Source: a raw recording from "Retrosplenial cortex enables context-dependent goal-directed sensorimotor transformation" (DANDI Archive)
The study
Thirsty head-fixed mice learn to lick for water within 1 s of a brief deflection of one whisker, but only while one of two background noises plays; the noises alternate every 20 trials. Licking after a tone is always rewarded. The authors ask how context changes the flow of cortical activity from sensation to movement.

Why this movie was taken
It is one of many task recordings, not chosen for what it shows. Left dorsal cortex of an awake mouse is imaged by widefield through the cleared skull; single cells are not resolved. The marker is jRGECO1a (brighter means more population calcium; mouse line inferred). One panel: dF/F minus each pixel's 25th percentile, black -3.3%, white +8.5%. Anterior right, lateral up, midline at the bottom; the top right corner is outside the brain. Pixels 27.8 µm; 200 frames over 0 to 29.85 s, each averaging 15 raw frames (0.15 s), lightly smoothed. Blood volume and motion are uncorrected. Events: 2.9 s whisker deflection in brown noise (rewarded context); 10.8 s no-stimulus trial; 21.9 s whisker deflection in pink noise (unrewarded context). No lick response was recorded in any of the three; other movements are not listed.

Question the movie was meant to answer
Does cortical fluorescence change around each trial, where and when, and does it differ between the two contexts?

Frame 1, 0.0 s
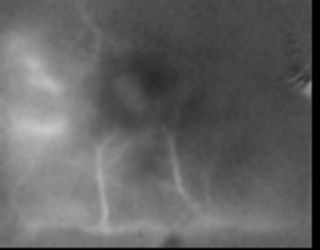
The dorsal cortex of an awake mouse is a sheet of connected areas: visual cortex at the back, whisker and limb somatosensory cortex further forward and lateral, and motor cortex toward the front. jRGECO1a reports calcium summed over many cells and their processes, with dendrites and axons probably contributing heavily. From other work, a whisker deflection travels through brainstem and thalamus to the opposite barrel cortex, then within tens of milliseconds to secondary somatosensory and whisker motor cortex; licking recruits frontal areas more widely. The experiment asks whether background noise changes how far that sensory signal spreads toward movement. Each 0.15 s frame will blur the fastest steps together.

Nearly three seconds before the first deflection, the cortex is already active and uneven. Posterior cortex is raised, with two elongated patches probably in or bordering visual areas, while central, probably somatosensory, cortex sits at or below its usual low level and frontal cortex stays near it. This is ongoing activity, perhaps tied to arousal or unlisted movement, not a response to these stimuli. The bright veins draining toward the midline sinus carry no neuronal calcium signal of their own; they suggest altered blood absorption or slight motion, so part of the surrounding elevation may also be vascular.

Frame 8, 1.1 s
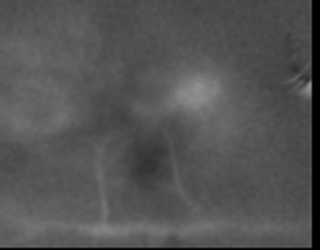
The cortex is still in spontaneous activity, almost two seconds before the first deflection, and the active area has shifted from posterior to anterolateral sensory cortex. Posterior, probably visual, cortex subsides over the whole second, from nearly 5% to about 1%. Meanwhile an anterolateral patch rises by 0.3 s, falls by 0.6 s, returns in an elongated form at 0.8 s and becomes compact by 1.1 s. It lies well lateral to the forelimb area, at or beside the expected place of tongue and jaw somatosensory cortex, so it probably represents the mouth or face.

These repeated, reshaping bursts within a few hundred milliseconds are too quick and local for blood volume alone, so they probably reflect brief synchronous firing and input in local populations. Orofacial movement could drive them, as could internally generated activity; nothing here separates the two. The veins fade alongside the posterior decline, so part of that slower fall may be vascular. Medial cortex, perhaps hindlimb area, has dipped locally by 1.1 s. Any whisker response must be judged against this sizeable baseline variation.

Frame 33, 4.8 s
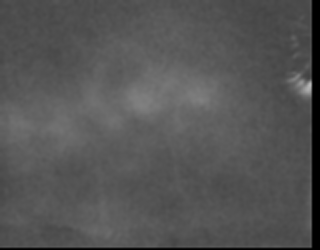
In the frame that begins about 0.1 s after the deflection, a compact patch of cortex lights up at the expected place of whisker barrel cortex, probably as thalamic input arrives from the deflected whisker. Its signal doubles from 1.3% to 2.8%, drops to 1.6% in the next frame and has gone by 3.3 s. Timing and place favour a sensory response, though one trial cannot exclude a chance burst. Secondary whisker cortex, just lateral, rises only slightly and frontal cortex shows no focal rise, which fits a signal that was sensed but did not engage action.

An orofacial burst was already under way. Anterolateral, probably tongue-jaw or face, cortex surged with posterior cortex at 2.2 s and stayed strong to 2.7 s, then fell from 3.3% to 0.7% as barrel cortex lit up. In trained mice a whisker deflection transiently suppresses tongue-jaw cortex on licked trials (PMC8285666), but here the burst may simply have ended. Anterolateral patches return at 3.6 s and merge into a peak at 4.5 s, just anterior to barrel cortex, as strong as the surge before the stimulus; this is probably ongoing or movement-related activity. Medial dips, deepest beside the midline at 1.7 s, have faded, as have the veins.

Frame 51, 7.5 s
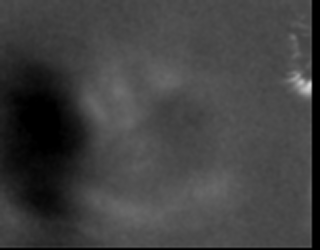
Neural activity in posterior, probably visual, cortex seems to switch off abruptly, more than four seconds after the deflection and with no listed event. This region is active at 6.2 s, weaker at 6.6 s and raised again to about 2% at 7.0 s, yet it is well below its usual low level by 7.4 s and below the scale by 7.5 s. jRGECO1a takes about 0.4 s to halve after drive ends in single visual cortex cells (PMC4846379), so so steep a fall suggests that firing stopped nearly together, probably through withdrawn visual drive (a blink or light change) or a synchronous silent state. Blood volume usually changes more slowly, and the steady tissue elsewhere argues against whole-brain motion, but a local optical artefact remains possible. A faint medial crescent, perhaps retrosplenial to medial motor cortex, rises at the same time.

Before this, activity alternated between regions: anterolateral, probably orofacial, cortex surged broadly toward frontal cortex at 5.3 s and again, compactly, at 6.6 s. A lateral patch near barrel cortex rose at 5.7 s, and probable barrel cortex itself reached about 3% from 6.9 to 7.2 s. Such patches without a deflection, at least as strong as the earlier one, weaken the case that it was evoked.

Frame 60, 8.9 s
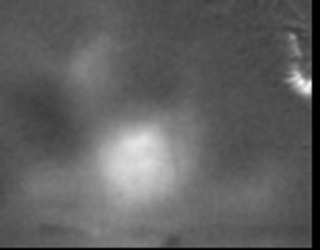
A large population in central-medial cortex, probably hindlimb and trunk somatosensory cortex, becomes strongly active with no listed stimulus. It is quiet at 8.4 s, clearly raised by 8.7 s and near the top of the scale by 8.9 s. The place and speed fit sensory feedback and motor-related input from a step or posture shift. Slight distortion at the brain's anterior edge and along midline vessels at 8.9 s hints at movement, but would not readily create such a broad, smooth patch. A weaker medial frontal rise could be linked motor cortex, and a lateral patch near auditory and secondary somatosensory cortex rises with them.

Posterior, probably visual, cortex did not simply stay off. It came back almost to its usual low level at 7.7 s, fell again within one frame, and was silent most widely at 8.0 s, when barrel and lateral cortex dipped too. The low shrank at 8.1 s, returned by 8.3 s and largely lifted by 8.9 s. This repeated switching weakens a single-blink explanation and favours repeated synchronous silences, which probably ended as the animal became more aroused or active. Blood-volume change alone is too slow for these swings. The no-stimulus trial, two seconds away, thus starts from a changing state.

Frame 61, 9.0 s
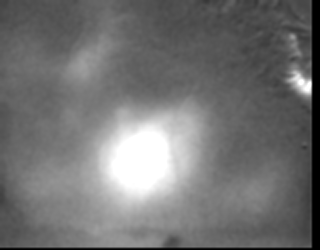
The probable hindlimb-trunk population is still being driven harder, and its neighbours are joining in. Within 0.15 s its calcium signal exceeds the top of the scale, so the true peak is hidden. The strongly active core stays in place, which suggests more firing and input within one body-part area, with calcium still accumulating, rather than a wave crossing cortex. A weaker flank strengthens just anterior to it and reaches laterally, probably forelimb somatosensory or adjoining motor cortex. The medial frontal patch and an elongated lateral patch between auditory and secondary somatosensory cortex also rise slightly.

This combination fits a larger limb or whole-body movement, with sensory feedback and motor-related signals arriving together. The remaining posterior low has now filled in, and much of the cortex is modestly raised, consistent with arousal. Motion or blood could contribute, because a mouse with a calcium-insensitive protein shows a similar smooth brightening around a lick, strongest at the posterior and midline edges. Stronger distortion along the anterolateral edge supports real movement but makes the faint, widespread rise less certain than the core.

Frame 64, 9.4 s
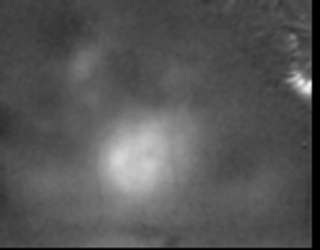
The strongly driven hindlimb-trunk population is becoming less active, probably because the peak of sensory and motor-related input has passed. The core is still off the top of the scale at 9.2 s, falls just within it by 9.3 s and is clearly lower, at about 6%, by 9.4 s. jRGECO1a takes about 0.4 s to halve after drive ends in single visual cortex cells (PMC4846379), so this drop may be largely calcium being cleared, but a signal still this high cannot show whether firing has stopped or only slowed. The activity fades in place, with a posterior subregion lingering, which again fits a body-part area rather than a travelling wave.

The anterior flank, medial frontal cortex and the general elevation subside too, and the anterolateral edge distortion eases, as expected if movement is easing; motion may therefore have added to that widespread rise. The lateral patch near auditory and secondary somatosensory cortex persists in a weaker, more compact form, while lateral somatosensory cortex beside it dips, so the return to baseline is uneven before the no-stimulus trial.

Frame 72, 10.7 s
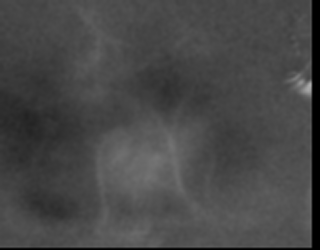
The hindlimb-trunk population is driven a second time before it quiets: its signal levels off at 9.6 s, climbs again at 9.8 s and then largely collapses by 10.2 s. With this second drive a much wider network joins briefly. At 9.8 to 9.9 s anterolateral cortex, probably tongue-jaw and face areas with forelimb cortex beside them, and an arc through frontal cortex rise together, while a medial frontal island stays lower. The anterior brain edge is distorted again at 9.8 s, so a limb or posture movement probably resumed and grew to involve more body parts, or arousal surged; motion may add to the broad rise. It occurs before the no-stimulus trial, with no listed event.

The whole network then quiets, and by 10.7 s posterior and central-lateral cortex fall below their surroundings, while hindlimb cortex stays slightly raised. Veins flanking it now stand out, partly because tissue signal has dropped; delayed, more oxygenated outflow after the burst could contribute, and increased blood volume could deepen the dips. The next trial therefore begins from a post-burst low.

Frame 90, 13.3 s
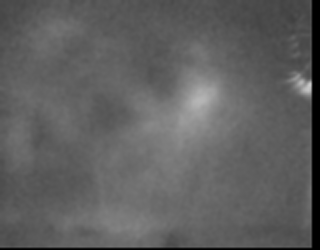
The cortex falls into deep regional silences and then recovers one area at a time, with no stimulus to drive it. Anterolateral, probably tongue-jaw and face, cortex and posterior, probably visual, cortex were already dipping at 10.7 s and darken further by 11.1 to 11.6 s, so the no-stimulus trial at 10.8 s did not start the decline. Hindlimb cortex meanwhile loses its residual elevation.

Anterolateral cortex recovers first: a small spot appears inside its low at 12.0 s, a broad elevation at 12.4 s, a dip again by 12.6 to 12.9 s, then a compact, strong patch at 13.2 to 13.3 s. Posterior cortex stays low, plunges again over its whole width at 12.6 s, and mostly refills in a single frame by 12.8 s; probable barrel and more posterolateral areas then rise. Such fast, separate swings are mainly neuronal, probably the slow synchronous fluctuations known from quiet wakefulness, so blood volume is at most a minor part of the post-burst dips. A small mouth or face movement could have triggered the last burst. Changes this large without a stimulus set a high bar for any single-trial response.

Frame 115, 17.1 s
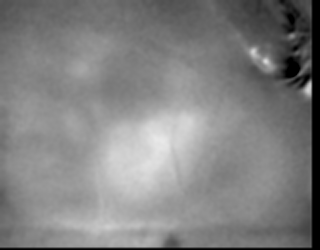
A body movement is now probably driving the hindlimb-trunk population again. This area is near 1.5% at 16.5 to 16.8 s and climbs above 6% by 17.1 s, with the active zone reaching anterolaterally toward probable forelimb cortex. Just before, at 16.5 to 16.7 s, probable tongue-jaw cortex and a focus at the barrel site were already strongly active while the brain edge was steady, so facial movement or sensation may have come first. Most of the cortex then rises and the anterior edge becomes more distorted than before, suggesting a vigorous limb or posture movement with arousal, though motion may add to that rise. The same population peaked more weakly at 13.8 s, again after tongue-jaw activity and with less edge distortion. The crossing vein stays darker than its surroundings, as expected if the core signal comes from neurons.

Between these bursts activity kept switching areas: a lateral somatosensory band from barrel to orofacial cortex at 14.6 s, then orofacial and posterior cortex at 15.3 s. Orofacial and adjoining frontal cortex dipped at 15.9 s while posterior cortex stayed active, then rebounded. That independence favours local synchronous silence over global blood-volume change. Veins were conspicuous after the 13.8 s burst, consistent with delayed oxygenated outflow.

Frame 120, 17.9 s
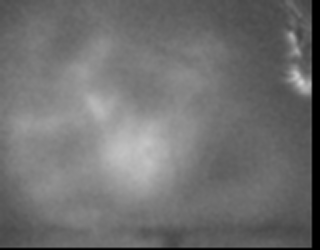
The movement-related network broadens from hindlimb-trunk cortex, then shuts down unevenly. Between 17.2 and 17.6 s the hindlimb core holds near 6% while activity extends anterolaterally, probably through forelimb cortex to a compact tongue-jaw or face focus, and an arc of frontal cortex rises around a lower medial frontal island. A similar arrangement appeared at 9.9 s, also late in a hindlimb burst, so probably a movement again recruits more body parts and motor areas as it proceeds.

From 17.7 s the anterolateral and frontal populations drop quickly, while the hindlimb core keeps a compact, weaker elevation at 17.9 s, from lingering input or calcium still being cleared. A small patch appears just posterolateral to it, at the posterior border of barrel cortex, perhaps whisker cortex or the rostrolateral visual area. Anterior edge distortion and the bright midline band ease as this happens, consistent with movement ending; some of the widespread rise and fall may therefore be motion, but the separate decay of the core favours neuronal activity there.

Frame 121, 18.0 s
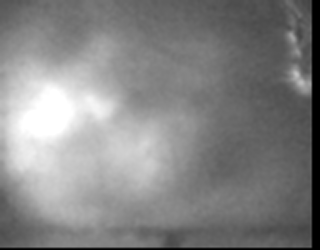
A large population in posterior, probably primary visual, cortex switches on almost together. It was only modestly raised at 17.9 s, and one 0.15 s frame later its core exceeds the top of the scale, hiding the true peak. Such an abrupt start fits a synchronous volley, probably visual input after an eye movement, eyelid opening or light change, although an internally generated rebound is possible; no stimulus is listed.

Weaker activity extends along the posteromedial flank, perhaps medial visual and retrosplenial cortex. The small patch at the posterior border of barrel cortex brightens strongly too, so it is probably the rostrolateral visual area, which lies between primary visual and somatosensory cortex and receives input from both (PMC12436497). It was already visible at 17.9 s, but at this frame rate that does not establish that it led.

Hindlimb cortex stays moderately raised, while frontal cortex barely changes and the anterior edge distortion does not worsen. This argues against whole-brain motion, and the jump is too fast for blood volume; scattered light probably widens the halo.

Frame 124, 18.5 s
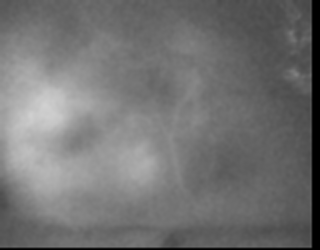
The visual volley is brief: posterior, probably primary visual, cortex recruits a wider population by 18.1 s, then its signal falls quickly. The off-scale core enlarges and the posteromedial flank strengthens, but by 18.3 s the core is back near the top of the scale and by 18.5 s only moderately raised. Much of this fall can be jRGECO1a decay, so the extra firing probably ended around 18.1 to 18.3 s. A short burst suits an eye movement, a blink or a rapidly adapting onset response better than sustained visual drive, but an internal event remains possible.

The small anterior patch, probably a higher visual area, fades with the core, supporting that linkage. Cortex between visual and hindlimb areas, perhaps posterior parietal, drops faster than its neighbours and becomes a local trough, from lost input or active inhibition. Hindlimb activity contracts to a compact posteromedial remnant. The vein in front of it reappears as tissue signal drops, and edge distortion eases, consistent with the earlier movement having ended.

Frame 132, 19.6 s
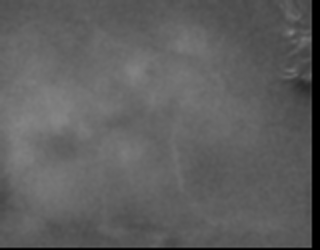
Posterior, probably visual, cortex is returning to a quiet state about two seconds before the unrewarded-context deflection. Its raised signal fades to about 18.8 s, mostly as calcium clears, but then persists, so some input probably continues. Posteromedial cortex, perhaps retrosplenial, brightens separately at 19.2 s and is gone by 19.5 s. The trough between visual and hindlimb areas outlasts the volley, which suggests less input or more inhibition there than in its neighbours rather than just faster decay; hindlimb cortex keeps only a weak elevation.

Small lateral populations take over: an elongated focus in or near posterior barrel cortex at 19.2 s, a patch in probable orofacial cortex at 19.5 s, then a compact focus lateral to barrel cortex, toward the secondary somatosensory area, at 19.6 s, again without a deflection.

Veins stand out from 18.9 to 19.2 s, over a second after the movement-related burst, as after earlier bursts, supporting delayed oxygenated outflow. They dim by 19.5 s as the midline and then the anterior edge change, so a slight brain shift may contribute to that dimming and the medial drop.

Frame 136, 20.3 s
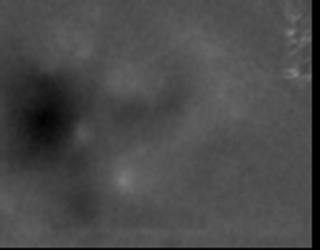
Posterior, probably visual, cortex drops into another deep silence about 1.6 s before the unrewarded-context deflection. Its weak signal persists at 19.8 s, turns into a low by 20.0 s and deepens and widens to 20.3 s, as expected if residual firing stops nearly together and jRGECO1a then decays. This supports the earlier idea that some input had continued after the volley. Lost visual drive or an internal silent state would both fit.

A small population at the low's anteromedial edge, perhaps a higher visual area, flares at 20.1 s and fades by 20.3 s. Such local activation beside deepening silence argues against blood volume or shading as the main cause. A second low forms posteromedially, perhaps in retrosplenial cortex.

Activity elsewhere stays patchy: anterolateral cortex and a band toward frontal cortex rise at 20.0 to 20.1 s, then subside, while a compact medial patch, perhaps trunk or parietal cortex, appears at 20.1 s and lingers. The anterior-edge change eases, so brain movement is an unlikely driver.

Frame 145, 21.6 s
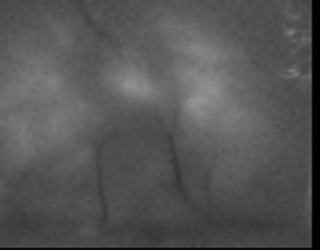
Posterior, probably visual, cortex passes through another deep silence, then rebounds just before the unrewarded-context deflection. The low barely deepens at 20.4 s, then drops below the scale by 20.6 s and stays there to 21.0 s, so its true depth is hidden. That second step suggests remaining firing stopped, rather than one smooth jRGECO1a decay. Recovery begins abruptly: about half of the low lifts by 21.1 s, a remnant persists anteromedially at 21.3 s, and the area is broadly raised by 21.6 s, so firing probably resumed locally at different times.

As the silence ends, a medial hindlimb-trunk patch rises at 21.0 s and fades. Anterolateral, probably tongue-jaw or face, cortex surges at 21.1 to 21.5 s and stays elongated. A patch in or just anterior to barrel cortex is clearly active by 21.6 s, about 0.3 s before the deflection, so activity there afterwards cannot simply be called evoked.

Veins darken progressively without a comparably broad burst just before, weakening my delayed-outflow explanation; dilation or changed oxygenation may contribute.

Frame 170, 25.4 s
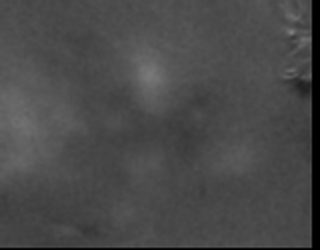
The cortex shows no clear wave toward action after the unrewarded-context deflection at 21.9 s. The pre-stimulus patch beside barrel cortex persists through the stimulus, and signal at the whisker site itself rises only from 0.6% to 1.5% by 22.1 s and is gone by 22.2 s. This could be a small whisker response, but it rides on activity already there, preventing attribution or fair comparison with the rewarded trial. What remains at 22.2 s lies about halfway to tongue-jaw cortex, and that region flares at 22.5 s, 0.6 s after the deflection, without a focal frontal rise.

Sensory and frontal populations then swing independently. Central somatosensory cortex drops at 23.0 s while posterior, probably visual, cortex rises; probable barrel and orofacial cortex are low by 23.4 s, and barrel cortex again at 24.6 s. Tongue-jaw sensory cortex then bursts from 24.8 to 25.1 s, with adjoining tongue-jaw motor cortex, to about 6%, its strongest signal so far, with no listed event. It has subsided by 25.2 s, leaving a compact patch near anterolateral barrel cortex. These opposing changes favour local synchronous firing and silence over blood volume. The veins' gradual fading fits slow vascular drift, while altered anterior and midline edges suggest a small brain shift.

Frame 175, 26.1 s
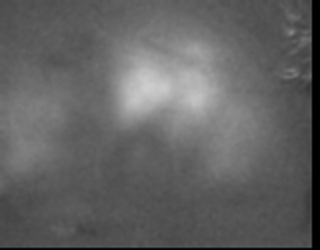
Anterior barrel and neighbouring anterolateral, probably tongue-jaw and face, cortex now fire strongly together more than four seconds after the deflection, with no listed event. A compact patch near anterolateral barrel cortex first gives way to activity further anterior at 25.5 s, which fades by 25.6 s as posterior, probably visual, cortex peaks. A band from anterolateral into frontal cortex then strengthens at 25.8 s. Barrel cortex rejoins at 25.9 s and its anterior part becomes the strongest focus by 26.1 s, while posterior activity eases.

Anterolateral and frontal populations thus rise before this second barrel surge, which would suit a whisking or orofacial movement followed by sensory feedback; an internally generated burst is equally possible. Hindlimb cortex stays near its low level, so this differs from the earlier hindlimb-trunk bursts. The anterior edge distortion does not worsen, making motion an unlikely cause. Like the tongue-jaw burst a second earlier, this sensory-to-frontal pattern exceeds anything in the first second after either deflection, so spread into frontal cortex alone cannot identify a whisker response or a lick decision.

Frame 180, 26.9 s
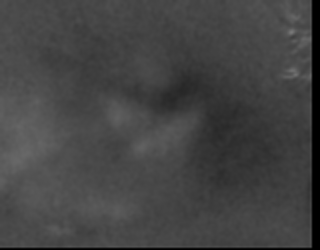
The barrel and anterolateral populations end their burst in steps, and the sensory-frontal network then falls nearly silent. At 26.3 s firing concentrates in a compact, near-maximal focus between the two earlier ones, probably in anterior barrel or adjoining face cortex, while a more medial band, perhaps forelimb cortex, joins. Most of this is lost by 26.4 s, when the focus falls from about 7% to 3% in one frame. That is faster than the 0.4 s half-decay reported for single visual cortex cells (PMC4846379), so population signals here can end quickly, perhaps helped by a drop in shared background, and the end of firing is hard to time from decay.

Local populations then take turns: anterolateral, probably orofacial, cortex at 26.6 s, and probable lateral barrel cortex again at 26.7 s with a small frontal island. By 26.9 s anterolateral and frontal cortex drop together into a low, as connected areas sharing lost excitation might. A weak medial somatosensory band remains active beside it, and posterior, probably visual, cortex fades only gradually, so neither global blood volume nor motion explains the low well.

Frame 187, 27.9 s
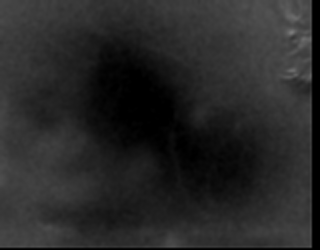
Somatosensory and frontal cortex sink into a wide, deep silence, probably a synchronous down state of quiet wakefulness, which one strong anterolateral burst briefly interrupts. Between 27.0 and 27.3 s only small lateral foci fire, mainly a compact probable barrel patch, while frontal and orofacial cortex sink further. By 27.5 s the low has widened to forelimb and barrel cortex and is deepest in frontal cortex, so the silence builds from the front before any burst.

At 27.6 s anterolateral cortex, probably tongue-jaw or face, surges toward frontal cortex inside this low, leaving a dark trough around its posterior and medial flanks. The trough is mostly what remains of the existing low, although surround inhibition could deepen it. The burst is largely lost by 27.8 s, and by 27.9 s much of probable barrel and adjoining somatosensory cortex is below the scale, with medial frontal cortex nearly as low. Recurrent excitation probably flared once and then failed, letting the silence resume and spread.

Posterior cortex dims less. A thin vein stands out as surrounding tissue darkens. Slight edge change and general dimming allow a minor motion or blood contribution.

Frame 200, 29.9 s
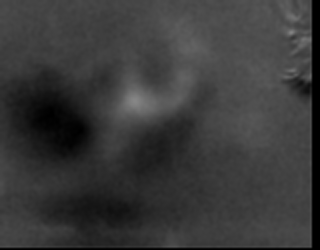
Somatosensory cortex is still largely in deep silence, broken by brief local bursts in one area after another, as could occur in quiet wakefulness. By 28.2 s the silence has taken in the anterolateral population that had just burst, which fits post-burst fatigue of recurrent excitation or lasting inhibition. From 28.7 to 28.8 s central cortex, probably hindlimb-forelimb, rises; tongue-jaw cortex follows at 29.0 s, then a strong, compact patch anterolateral to barrel cortex at 29.1 s, while the barrel site itself stays low. By 29.3 s that patch is only a weak remnant and central cortex is low again; by 29.4 s barrel and posterior lows have joined. Central cortex returns at 29.6 s, and at 29.9 s a compact probable barrel focus and an arc toward face cortex light up around the remnant of the lateral low, so recovery may begin at its margin.

Posterior, probably visual, cortex stays slightly raised until 28.5 s, then falls into its own lasting low, so silence is controlled locally, not by blood volume alone.

No event is listed here, yet these swings rival those around either deflection. Single trials therefore cannot show a context difference; averaging many could.

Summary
The dorsal cortex of this awake mouse behaves as a set of linked areas whose local populations fire and fall silent together, largely independently of the listed events. jRGECO1a reports their summed calcium. Probable barrel and anterolateral (tongue-jaw and face) cortex flare repeatedly, sometimes with frontal cortex, most strongly at 24.8 to 25.1 s and 25.9 to 26.3 s. Probable hindlimb-trunk cortex bursts at 8.7 to 9.9 s, 13.7 to 14.0 s and 17.0 to 17.9 s, as limb or posture movements might cause. Posterior, probably visual, cortex fires an abrupt volley at 18.0 s, and falls silent around 7.5 to 8.6, 11.3 to 12.6, 20.6 to 21.0 and 28.7 to 29.9 s. Frontal then somatosensory cortex falls silent from 26.9 to 27.9 s, and recovers only piecemeal. A barrel patch just after the first deflection is the best candidate sensory response. Slow vessel changes, from bright veins at 0 s to dark ones at 21.6 s, show that blood or motion signals are superimposed.

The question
Partly: fluorescence clearly changes around every trial, but the movie cannot show that the trials caused it or that contexts differ. In the rewarded context, a compact patch at the barrel site doubles from 1.3% to 2.8% in the frame starting 0.1 s after the 2.9 s deflection and is gone by 3.3 s, with no clear frontal rise. In another mouse's rewarded trial that ended in a lick, most of dorsal cortex followed barrel cortex one frame later; nothing like that happens here. Around the 10.8 s no-stimulus trial, cortex continues a decline already visible at 10.7 s. In the unrewarded context, a patch beside barrel cortex is already active at 21.6 s, and the rise at the barrel site after 21.9 s is under 1%, so it cannot be attributed to the whisker. Neither deflection led to a recorded lick. With one trial each and larger spontaneous swings, context remains untested.

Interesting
1. Visual cortex falls silent locally while other areas stay active (around 8, 12.6, 20.7 and 29.9 s), sometimes returning and failing again within a frame or two. This could be lost visual drive or a local down state in wakefulness. I am fairly confident the lows are mainly neuronal, because a calcium-insensitive mouse showed no comparable local lows, but unsure of the cause. Eye video, recordings in darkness and silicon probes would separate these.

2. Probable tongue-jaw cortex is active just before two of the three hindlimb-trunk bursts (13.2 and 16.7 s), and anterolateral and frontal cortex join late in two of them (9.9, 17.6 s). Movement may recruit body parts in sequence, or arousal may spread. The order is clear but rests on three bursts; its link to movement is moderately likely. Paw and face video aligned to many bursts, with motion correction, would test it.

3. The visual volley at 18.0 s follows a probable movement burst, with a small patch, probably rostrolateral visual cortex, already visible at 17.9 s. It could be an eye movement, a blink or an internal rebound linking visual areas. Confidence is low, from one event. Eye tracking and faster imaging, in light and darkness, could establish cause and order.

